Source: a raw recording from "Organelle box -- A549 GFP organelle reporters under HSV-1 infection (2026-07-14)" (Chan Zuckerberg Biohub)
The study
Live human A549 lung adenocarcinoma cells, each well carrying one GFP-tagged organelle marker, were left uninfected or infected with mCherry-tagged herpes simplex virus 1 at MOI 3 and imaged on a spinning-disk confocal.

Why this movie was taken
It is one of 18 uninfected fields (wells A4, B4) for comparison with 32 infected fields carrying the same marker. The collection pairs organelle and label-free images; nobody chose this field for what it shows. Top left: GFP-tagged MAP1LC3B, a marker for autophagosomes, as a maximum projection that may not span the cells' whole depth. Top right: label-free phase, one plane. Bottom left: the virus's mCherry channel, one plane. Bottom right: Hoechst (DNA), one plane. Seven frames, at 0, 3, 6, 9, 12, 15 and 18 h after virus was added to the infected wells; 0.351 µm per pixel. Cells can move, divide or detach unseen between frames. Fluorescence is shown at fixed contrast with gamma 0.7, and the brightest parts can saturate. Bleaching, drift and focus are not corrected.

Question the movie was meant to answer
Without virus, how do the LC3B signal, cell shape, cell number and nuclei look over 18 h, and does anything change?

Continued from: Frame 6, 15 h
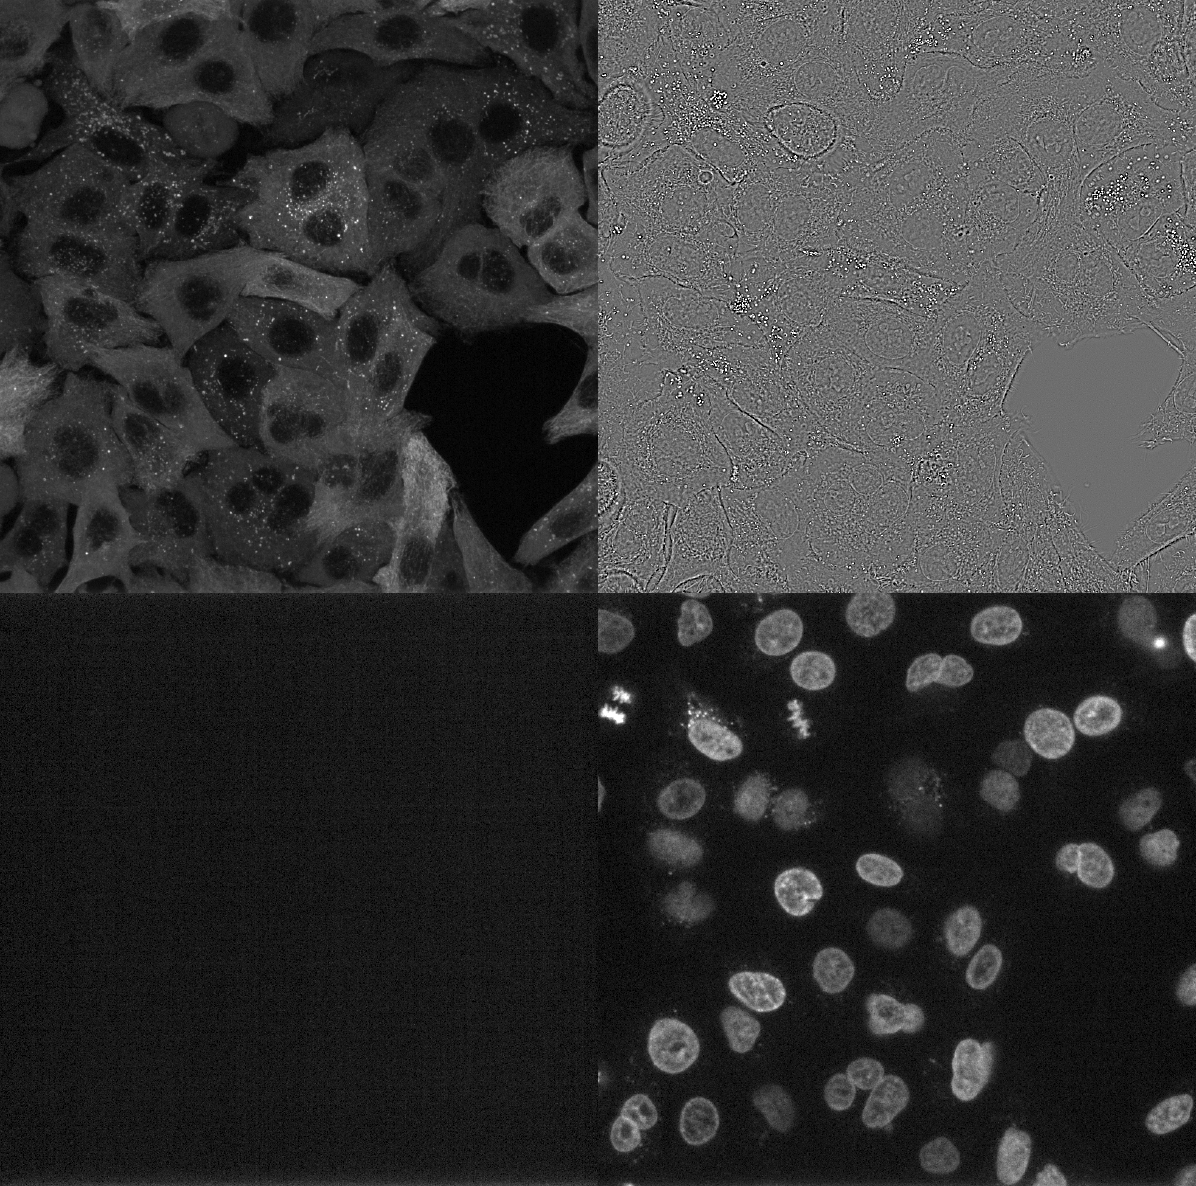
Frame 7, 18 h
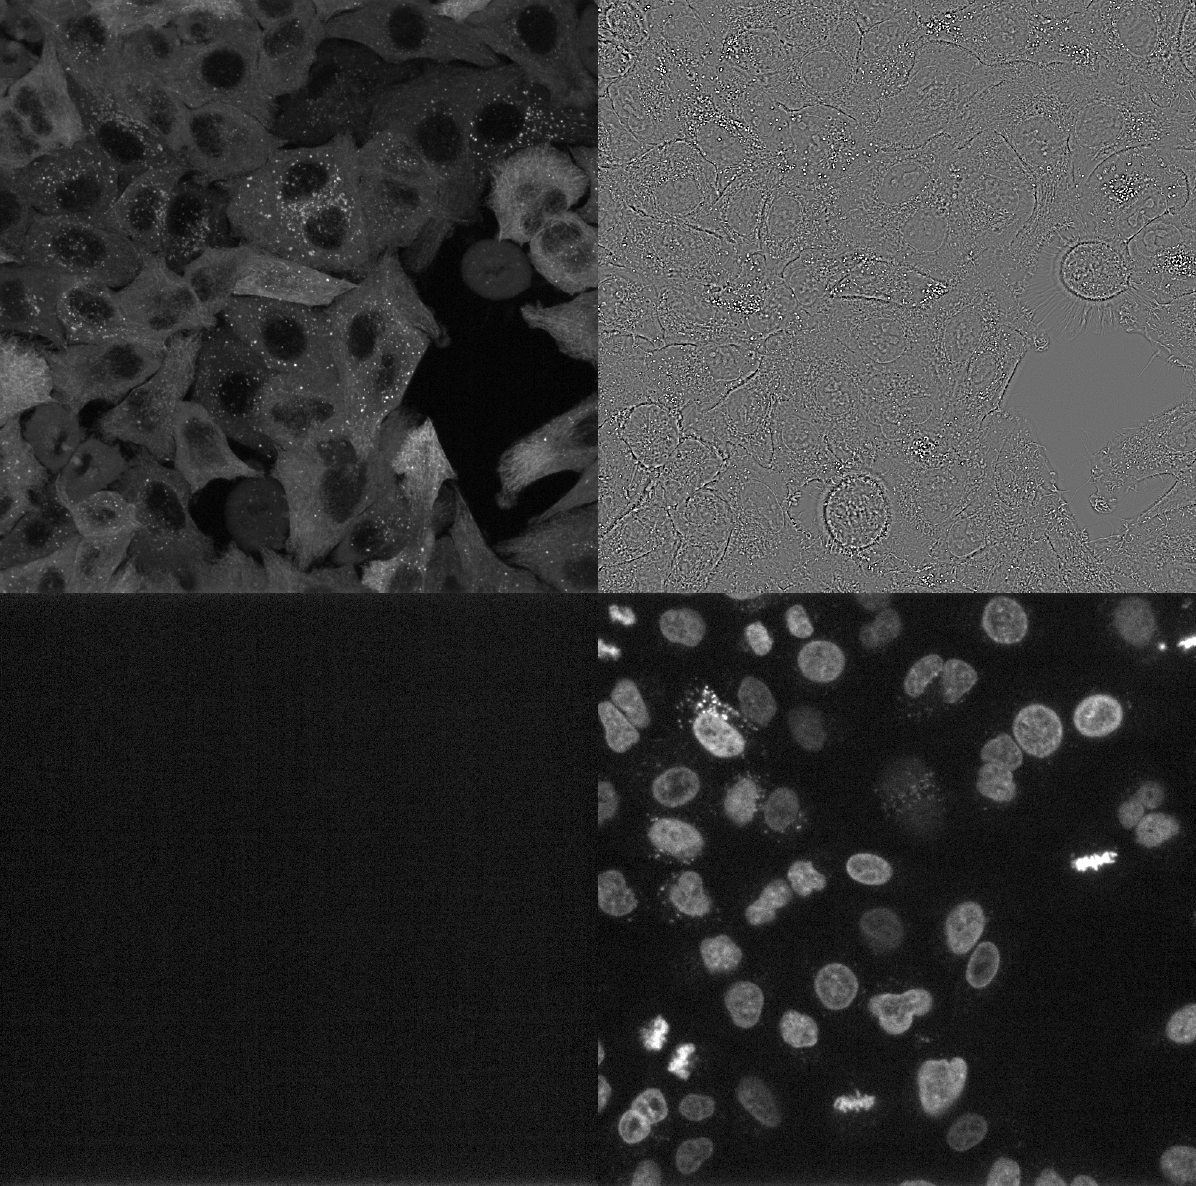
Five cells are now in mitosis, so this uninfected population is still cycling at 18 h. Two of them had multipart nuclei at 15 h: the cell bordering the gap had a large nucleus with a smaller lobe, and the lower-central cell had three. Each has rounded and now shows a single chromosome plate. Once the envelopes break down, one spindle can gather chromosomes from separate nuclei, although an extra pole or a faulty division remains possible. The gap-side cell leaves radial retraction fibres. The upper-right cell, cut by the edge, seems to have a plate too, and the lower-left and upper-left cells have separated chromosome sets; the lower-left pair is already cleaved by a boundary.

Both mitotic cells from 15 h have re-formed interphase nuclei, and the left-edge pair meets at a clear boundary. One daughter of the 12 h metaphase cell now has a two-part nucleus, so multipart nuclei can arise even after a division that cleaves. Paired small nuclei replacing single ones elsewhere suggest further divisions missed between frames.

LC3B is again mostly diffuse in mitotic cells: the three-nucleus cell went from about 55 puncta to about five on rounding. The central binucleate cell keeps abundant puncta, slightly denser than before. Across the field, bright puncta per cell area remain on the plateau reached by 6 h, below the 0 h level. Cells have packed together, but the gap persists and no longer shrinks, partly because the gap-side cell rounded; mCherry stays empty.

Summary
These uninfected lung carcinoma cells spread, migrate and cycle while autophagy runs at an uneven basal level. Lipidated GFP-LC3B on autophagosomes forms puncta over a diffuse cytosolic pool; their number reflects formation minus clearance, not flux. Narrow cells flattened and loose clusters merged, raising cell cover from about 52% to 77% by 9 h and 85% by 18 h. Two small rounded cells at the left edge had spread by 3 h. Bright puncta per cell area fell by over 40% from 0 to 6 h, then stayed level, though several cells regained prominent puncta by 9 h. Mitosis was first caught at 12 h (three cells), then at 15 h (two, plus one possible at the edge) and 18 h (five). Mitotic cells rounded and lost most visible puncta, which had returned in the progeny of all three 12 h cells by 15 h. The metaphase cell from 12 h had made two respread daughters by 15 h, but the two cells inferred from a division at 6 h looked like one binucleate cell from 9 h. One cell probably died by apoptosis at 9–12 h. By 18 h cells were packed around one main remaining gap.

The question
Partly answered. Without virus, LC3B puncta are heterogeneous between cells, but their field-wide density falls early (0–6 h) and then plateaus. Puncta per nucleus fall by about a third, so spreading alone does not explain it; the diffuse signal dims only about 10%, so bleaching is an unlikely sole cause. Two other control fields, one from each well, also fall over the first 9 h, so an early drop in infected wells should not be credited to virus without this baseline. Cells flatten, then crowd. Nuclear profiles rise from roughly 40 to 65, through division and probably immigration, but multinucleate cells make this an imprecise cell count. Most nuclei stay oval in interphase; mitotic, lobed and multipart nuclei are part of the baseline. mCherry stays empty throughout. Three-hour gaps, focus changes and lack of a flux assay limit the answer.

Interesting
1. Cytokinesis may fail. The two apparent cells at 6 h look merged by 9 h, and both cells in anaphase/telophase at 12 h left close or touching nuclei at 15–18 h. This could generate polyploid cells, perhaps aided by Hoechst illumination. Closeness alone is weak evidence: the left-edge pair of 0 h lacked a clear LC3B boundary at 9 h yet showed one at 12–15 h. Confidence is moderate for the first, low for the others. Test with a membrane marker, minute-scale imaging and dye-free, low-light controls.

2. Cells with multipart nuclei can enter mitosis: two such cells at 15 h each show one plate at 18 h. Separate nuclei may share a spindle and risk missegregation, as reported for binucleate cells after asbestos exposure (PMC5355243). Confidence is fairly high for entry, low for outcome. Test by following labelled histones and centrosomes.

3. Puncta fall and return around division. The central cell's count drops by half or more by 6 h and is back at the mother's density by 9 h; the three 12 h mitotic cells repeat this by 15 h. Repressed autophagosome formation in mitosis is known, but LC3 puncta are a poor readout of it (PMC7138195), and rounding could hide some. Confidence is fairly high for the drop and return, low for the cause. Test with ATG13 or WIPI2 imaging every few minutes.

